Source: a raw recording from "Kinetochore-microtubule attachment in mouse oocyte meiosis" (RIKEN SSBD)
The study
The authors ask how the stability of attachments between kinetochores and microtubules is regulated in space and time during meiosis I in mouse oocytes, including the roles of Aurora B/C kinases and the phosphatase PP2A.

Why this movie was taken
It is one of a set of recordings of oocytes expressing different PP2A regulatory subunits (B55, PR72 or B56), each fused to three mEGFPs, so that their locations can be compared. This oocyte expresses B55, according to the folder and file names. No drug or other treatment is recorded. Left panel: confocal fluorescence, a maximum projection of 17 planes 1.5 µm apart, so depth is lost; green is the B55 fusion, magenta is H2B-mCherry (chromosomes). Right panel: transmitted light, middle plane only. The field is 30 µm wide (0.068 µm per pixel in the raw data). There are 57 frames, about 15 min apart, from 0 to 839.2 min; 11 are missing and black. The stage at the first frame is not recorded. Contrast is fixed per channel for this movie alone, so weak green may be mostly background; bleaching is uncorrected. Whole-field jumps are probably microscope re-centring.

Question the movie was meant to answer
Where is the B55 fusion relative to the chromosomes, and does this change over time?

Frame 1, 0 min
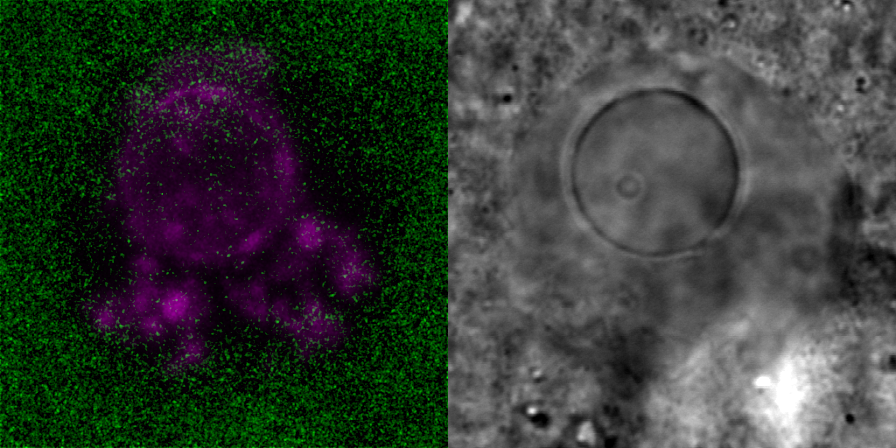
This is a fully grown mouse oocyte still arrested in prophase I, with its nucleus, the germinal vesicle, intact. Transmitted light shows the smooth nucleoplasm set in granular cytoplasm and holding one large, round nucleolus about 11 µm across, with a small vacuole-like inclusion. H2B-mCherry outlines this nucleolus and marks chromatin clumps beside it. This resembles the "surrounded nucleolus" arrangement, which in other work goes with transcriptional silencing and competence to mature.

When Cdk1 activity rises, such an oocyte normally breaks down its nuclear envelope, condenses its bivalents and builds a spindle without centrosomes. Kinetochore-microtubule attachments then stabilise over hours, before homologous chromosomes separate and a polar body forms. Aurora B/C phosphorylation destabilises attachments, and PP2A can oppose it. PP2A's regulatory subunit directs where the phosphatase acts, so the experiment asks whether B55 reaches the chromosomes or stays elsewhere.

For now, B55 appears mainly cytoplasmic: its weak, grainy signal surrounds the nucleus but thins sharply within it, suggesting that the intact envelope keeps the fusion out. Sparse B55 specks overlie the chromatin at one side of the nucleolus, but noise or cytoplasm above or below, merged by projection, could explain them. Chromatin recruitment is not established.

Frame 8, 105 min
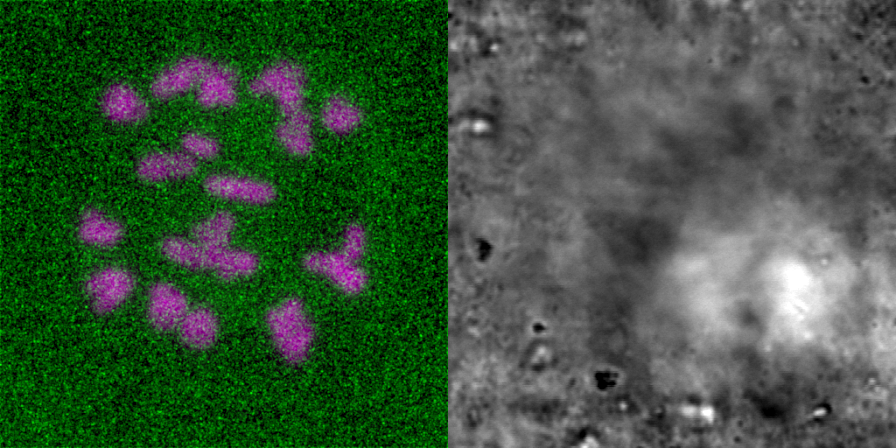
The oocyte has resumed meiosis and entered prometaphase I. Its germinal vesicle broke down between 15 and 30 min: the nucleolus vanished and B55 flooded the space it had been kept out of. This supports the intact envelope as the barrier. The entry looks like passive mixing, probably after Cdk1 dismantled the envelope and lamina.

At 30 min the chromatin was a ragged, contracted mass. By 60 min it had condensed into mostly separate bodies, and these have since become smoother, better separated and spread over about 20 µm. The mouse oocyte should have 20 bivalents; fewer are resolved because some touch or overlap in projection. In other mouse oocytes, growing acentrosomal microtubules carry bivalents outward over a ball-shaped early spindle. That probably drives the spreading here, but microtubules are unlabelled. No metaphase plate has formed.

B55 is diffuse around and over the bivalents, without clear kinetochore-like spots, so access alone has not produced detectable chromosome enrichment.

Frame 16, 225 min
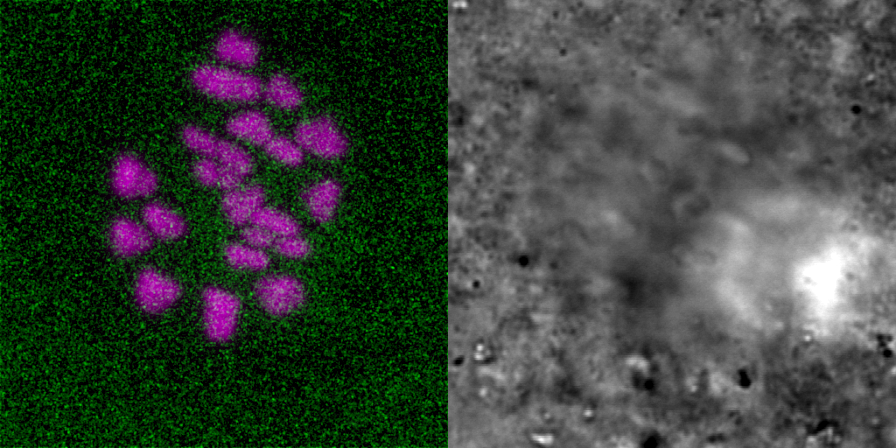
The oocyte is still in prometaphase I, but its bivalents have begun to gather after a long scattered phase. They spread further first, from about 19 to 24 µm across by 180 min, then drew in to about 16 µm by 225 min while staying about 21 µm along the other axis, so the area they occupy shrank by more than a quarter. Many now form an elongated central group with others on both sides. By 195 min the elongated bivalents also lie mostly along one shared direction, and still do at 225 min, as expected if a spindle axis is emerging and homologues are starting to be drawn toward opposite sides. This is probably early congression as the spindle becomes bipolar, but a spindle turning relative to the projection could also narrow the array; neither kinetochores nor microtubules are labelled here.

B55 signal has faded overall, from bleaching or real loss. At 165 min it is stronger among the bivalents than outside them, perhaps because the organelle-poor spindle region holds more soluble protein, and that contrast persists at 225 min. Over the bivalents themselves B55 is slightly weaker than beside them, and no kinetochore-like spots have appeared.

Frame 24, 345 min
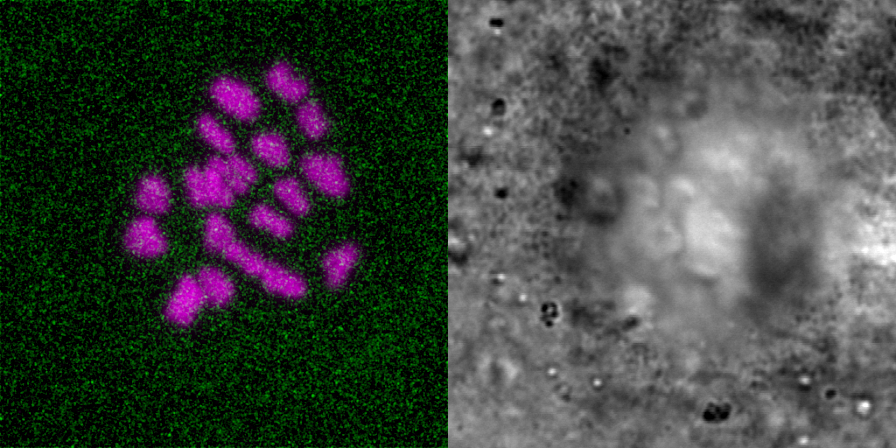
The oocyte remains in prometaphase I, about 5.5 h after nuclear breakdown, with its bivalents individualised but no metaphase plate. The gathering seen by 225 min has been kept. The central group loosened by 285 min, but the bivalents occupied nearly the same area until 300 min and then drew in a little further, to about 16 by 18 µm. This supports early congression rather than a passing change of view.

The array also turned. Its long axis and the shared direction of the elongated bivalents had both swung by roughly 20° by 285 min, as if the spindle, or the whole oocyte, rotated as a unit. Many bivalents still lie along that common diagonal, and the array is longer across it than along it. This is what a loose belt around the middle of a bipolar spindle would look like, with homologous kinetochores pulled toward opposite poles. Biorientation may therefore be starting, although outlying bivalents and unlabelled kinetochores leave this unproven. In other mouse oocytes, stable attachments likewise accumulate over hours.

B55 remains weak and diffuse, still marginally stronger among the bivalents than outside the array, but with no kinetochore-like spots or chromosome enrichment accompanying this ordering. Loss of signal could hide a small recruited pool.

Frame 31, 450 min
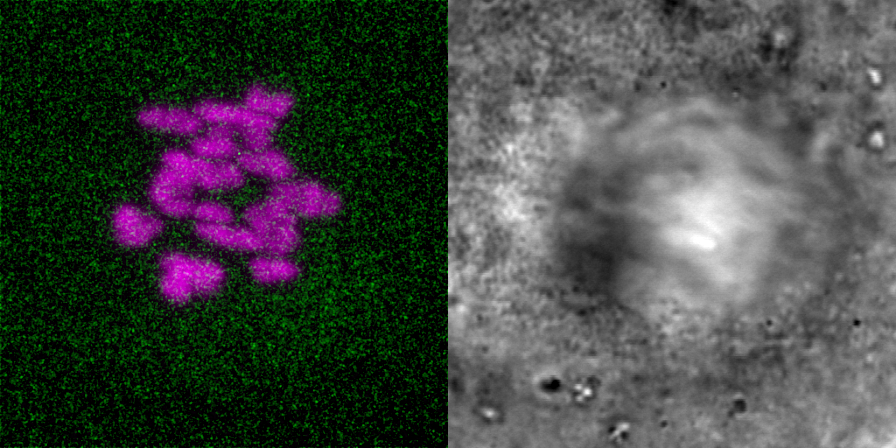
The spindle now appears to be pulling most bivalents along one shared axis, about 7 h after nuclear breakdown, which strengthens the case for biorientation. Through 375 min most bivalents were still plump; a few looked longer at 405 min, and by 450 min many are slender, some about 4 µm long, and lie nearly parallel. The missing frames on either side of 405 min leave the speed unknown. Stretch like this is expected when homologous kinetochores are drawn toward opposite poles while chiasmata hold the homologues together, although tilting into the image plane could also lengthen them. Fine striations along roughly the same axis, with arcs at the edge of the organelle-poor zone, fit a bipolar spindle. That axis has turned from the earlier diagonal, so the spindle or the whole oocyte probably rotated.

The array has shortened across this axis, from about 18 to 15 µm, but bivalents remain spread along it, and the rounder outliers look unstretched. Tension therefore seems to precede a metaphase plate.

B55 remains faint and diffuse. Its slight excess around the bivalents has gone by 405 min, and it is dimmer over the stretched bivalents than beside them, the opposite of recruitment.

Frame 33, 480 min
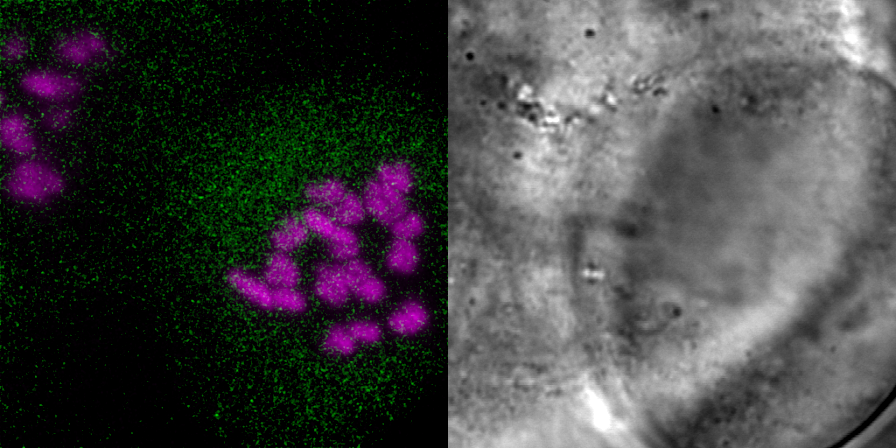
The oocyte has gone through anaphase I, about 7.5 h after nuclear breakdown, and is probably extruding its first polar body. At 465 min the bivalents still formed one loose array, many stretched along the spindle axis. By 480 min there are two chromosome groups with a clear gap of about 13 µm: one runs beyond the field, the other lies in a rounded compartment near the zona, probably the polar body.

In other oocytes, APC/C activation frees separase to cleave arm cohesin, turning the stored tension into homologue separation, while cortical actomyosin pinches off the polar body. No tight metaphase plate preceded this, so one either formed and dissolved between frames or was not needed here. No lagging chromosomes bridge the gap, although one group is cropped.

B55 fills the cytoplasm around the chromosomes in the probable polar body, without spots on them. It appears brighter there than around the other group, but projection depth could explain this.

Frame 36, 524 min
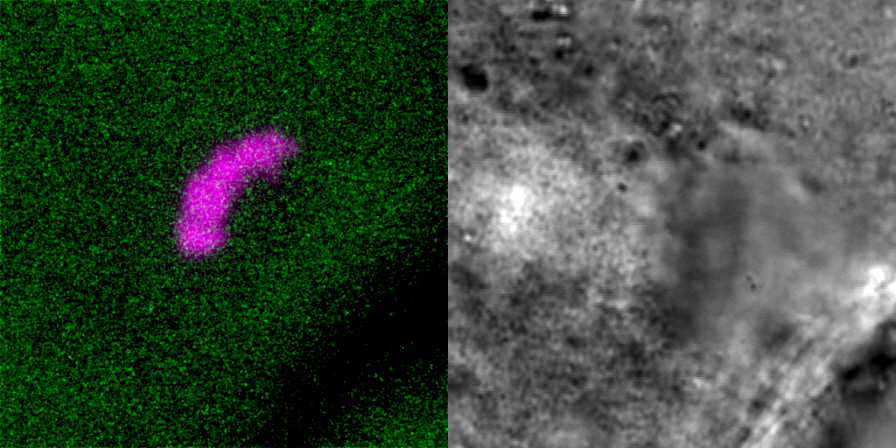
The oocyte has separated from its first polar body and is in the telophase I to meiosis II transition. By 510 min a B55-free cleft lies between their cytoplasms, which strengthens the polar body reading, although the frames cannot show whether abscission is complete.

The retained chromosomes were distinct at 480 min, merged into an arc by 495 min, and now form a smooth crescent about 11 µm long with no sign of decondensing. Its concave side faces an organelle-poor zone toward the polar body, probably remnant midzone or an early meiosis II spindle. The polar-body chromosomes were still scattered at 495 min, then left the field. In other oocytes, Cdk1 activity rebounds after anaphase I, so no nucleus re-forms.

B55 is now diffuse throughout the oocyte cytoplasm and not enriched on the crescent. Its return as the oocyte was re-centred favours imaging depth over unequal partition for the earlier contrast.

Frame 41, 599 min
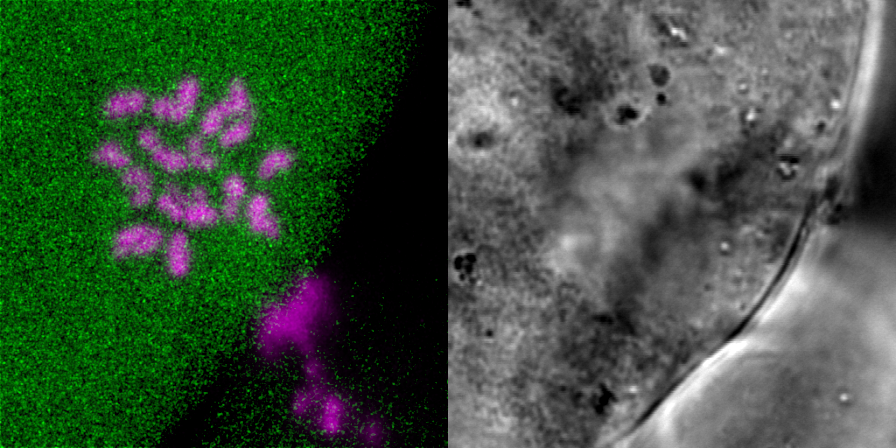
The oocyte has entered prometaphase of meiosis II. Its retained chromosomes stayed packed in a crescent through 554 min, loosened into a lobed band by 569 min, and at 599 min are mostly separate short bodies, about 2-3 µm long, spread over roughly 13.5 µm. They never decondensed, which supports high or rebounding Cdk1 activity. The bodies are probably dyads, sister chromatids still joined; 20 are expected, but overlap hides some. A reassembling spindle is probably spreading them, and the organelle-poor zone now overlaps the array. However, the oocyte edge has also changed orientation, so a disc once seen edge-on may now be nearly face-on.

Polar-body chromosomes have come back into view as one blurred clump and a trail of smaller ones, with no second ordered array.

B55 appears brighter across the oocyte, through new synthesis or a shallower imaging depth, yet shows no spots on the dyads. Around the polar-body chromosomes it is almost absent at 569 and 599 min, although their H2B signal is still readily visible. Imaging depth would be expected to dim both markers, so it probably does not explain all of this; the polar body may be leaking or degrading the soluble fusion while chromatin-bound H2B stays behind.

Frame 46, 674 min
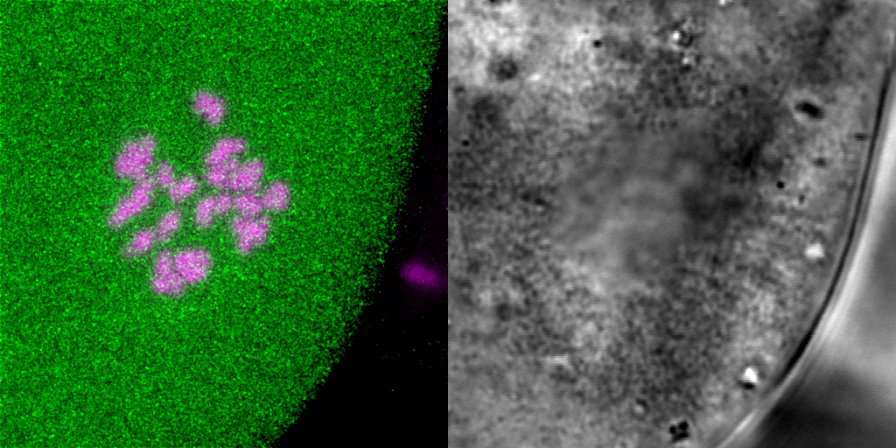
The oocyte remains in early meiosis II, probably prometaphase, with no recognisable metaphase plate. Its dyads keep changing neighbours, opening a ring-like gap by 629 min that later breaks up, and one dyad stands apart from 659 min, consistent with microtubules still moving and reorienting them. The array stays about 11-14 µm across without steadily tightening. However, a plate seen from a spindle pole would also look like a disc in projection. The organelle-poor zone has become rounder and the visible cortex lies farther from the dyads, so the oocyte probably turned, rather than the spindle leaving its normal position near the cortex.

The polar-body chromosomes resolved into several compact bodies at 644 min before mostly leaving the field; they have remained condensed without an ordered array.

B55 brightens gradually, which bleaching cannot explain; continued synthesis or changed imaging depth could. Even with this stronger signal, no spots appear on the dyads, making weak signal a less likely explanation for their absence.

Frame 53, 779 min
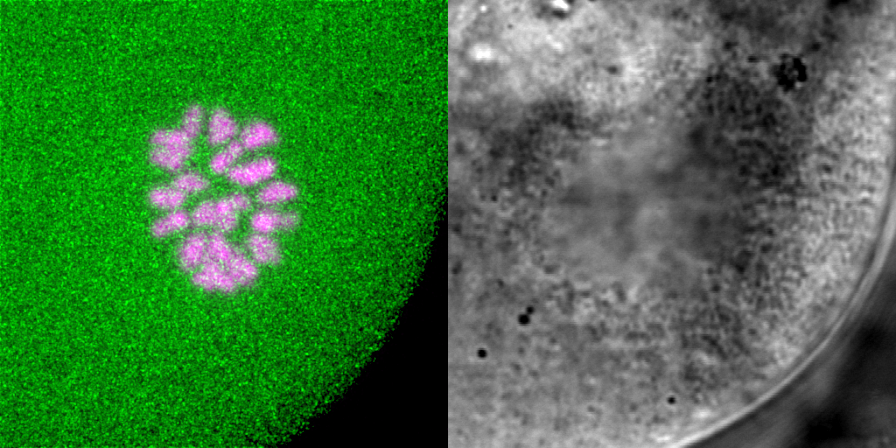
The oocyte stays in meiosis II with its dyads in a single array, about 5 h after anaphase I, and the array is becoming more ordered. The dyad that stood apart at 674 min had rejoined by 704 min. At 734 min the dyads formed a nearly closed ring around an empty centre, which filled again by 749 min. Another dyad strayed on the cortex side from 704 to 734 min and one lay apart there at 764 min, so microtubules probably still move individual dyads in and out. At 779 min no dyads lie apart and the array is an oval of about 10 by 12.5 µm. It was about 13 µm wide just 15 min earlier, so lasting compaction is unproven.

Many peripheral dyads now point outward around a few central ones. The ring and then this rosette fit a prometaphase or metaphase array viewed roughly along the spindle axis, though unlabelled poles leave that unconfirmed. In other mouse oocytes, Emi2 inhibits APC/C to hold metaphase II until fertilisation; nothing here shows sister separation.

B55 stays diffuse and keeps brightening, but more slowly than before. It forms no spots on the dyads, so this ordering brings no detectable recruitment.

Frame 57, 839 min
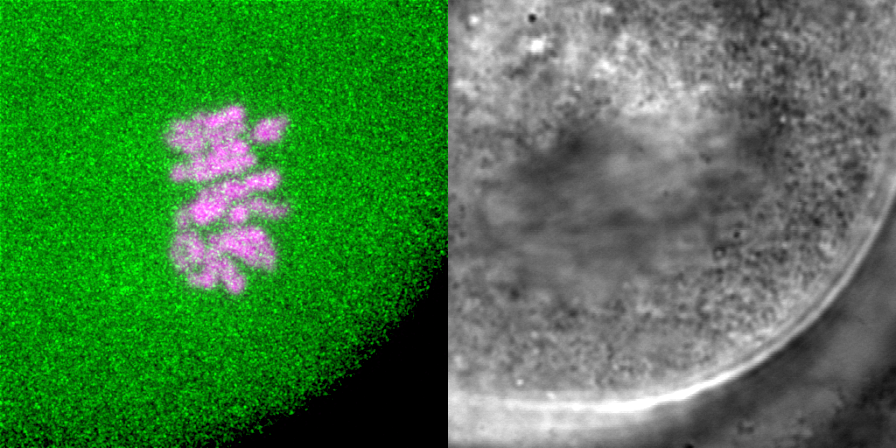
The oocyte ends the recording in meiosis II, with its dyads in a broad, loosely aligned band now seen nearly side-on. The array was still a rosette about 11 by 13 µm at 794 min, but by 809 min it had narrowed across one axis while staying about 13 µm along the other. That abrupt one-axis change fits a turning spindle or oocyte better than rapid congression, and supports the earlier end-on reading.

Many dyads now lie parallel, across the band and roughly along faint striations in the organelle-poor zone, as expected when sister kinetochores are pulled toward opposite poles. One dyad projected from the band on the side away from the cortex at 809 min but no longer does by 839 min. At about 8 µm thick, the band fits late prometaphase or a loose metaphase II, and no sister separation is visible.

B55 remains diffuse. After nuclear breakdown it showed no detectable kinetochore or chromosome enrichment in either division, although a small bound pool could hide beneath the cytoplasmic signal.

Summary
A mouse oocyte completes meiosis by dismantling its nucleus, building spindles without centrosomes and dividing twice without reforming a nucleus. This oocyte began in prophase I with its nucleus intact, and broke it down between 15 and 30 min. Its bivalents condensed, spread to about 24 µm by 180 min, then gathered by 225 min and went on drawing together. From about 195 min the elongated ones lay along a shared axis, and by 450 min many were stretched along it, as expected when homologues are pulled toward opposite poles while chiasmata hold them together. Homologues separated between 465 and 480 min, and a cleft marked the first polar body by 510 min. The retained chromosomes packed into a crescent, stayed condensed and spread again as probable dyads by 599 min. These shifted through prometaphase II, formed a ring at 734 min and a loosely aligned band by 839 min, without sister separation. B55 was kept out of the intact nucleus, then stayed diffuse while its signal fell and later rose. Microtubules and kinetochores were unlabelled, so attachment states are inferred.

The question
Before nuclear breakdown B55 is mainly cytoplasmic, apart from the chromosomes (0 min). It then floods the former nuclear space and surrounds them (from 30 min). Between 165 and about 375 min it is somewhat stronger among the bivalents than outside the array, but over the chromosomes themselves it is mostly a little weaker than beside them, in both divisions. Its access to chromosomes therefore changes, but no enrichment on chromosomes or kinetochore-like spots follows. In a B56 oocyte from the same set, the fusion is visibly enriched on the meiosis II chromosomes, so such imaging can reveal recruitment. Antibody staining in other work also found B55α throughout the oocyte without specific accumulation after nuclear breakdown, but mainly in the nucleus before it (PMC5432312), unlike this fusion. The movie answers partly: the exclusion and later diffuse distribution are clear, but absence of binding is not. Meiosis I, the stage of interest, has the weakest signal; projection, 15-min gaps and no kinetochore marker could hide a small or brief pool.

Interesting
First, many bivalents stretched before any tight metaphase plate appeared, and none was seen before anaphase I. Tension may not require full alignment, or a plate may have formed between frames. I am moderately sure of the stretching, less of the missing plate. Imaging every 1-2 min in 3D with kinetochore and microtubule markers would test this.

Second, B55 signal rose strongly after anaphase I, which bleaching cannot explain. Of two other B55 oocytes that divided, one brightened in a similar way and one only slightly. Continued synthesis from any injected mRNA, slower degradation or shallower imaging could explain it. I am sure of the rise, not its cause. A co-expressed inert fluorescent protein and whole-oocyte quantification would separate these.

Third, polar-body chromosomes stayed condensed but scattered while the oocyte's dyads reorganised into an array, and B55 nearly vanished around them from 569 min although it had filled the polar body at 510 min. The polar body may lack a working spindle and be leaking or degrading soluble protein. Confidence is low to moderate, because its chromosomes often left the field and imaging depth varies. Microtubule labelling, an inert soluble marker and a Cdk1 sensor in both compartments would test this.

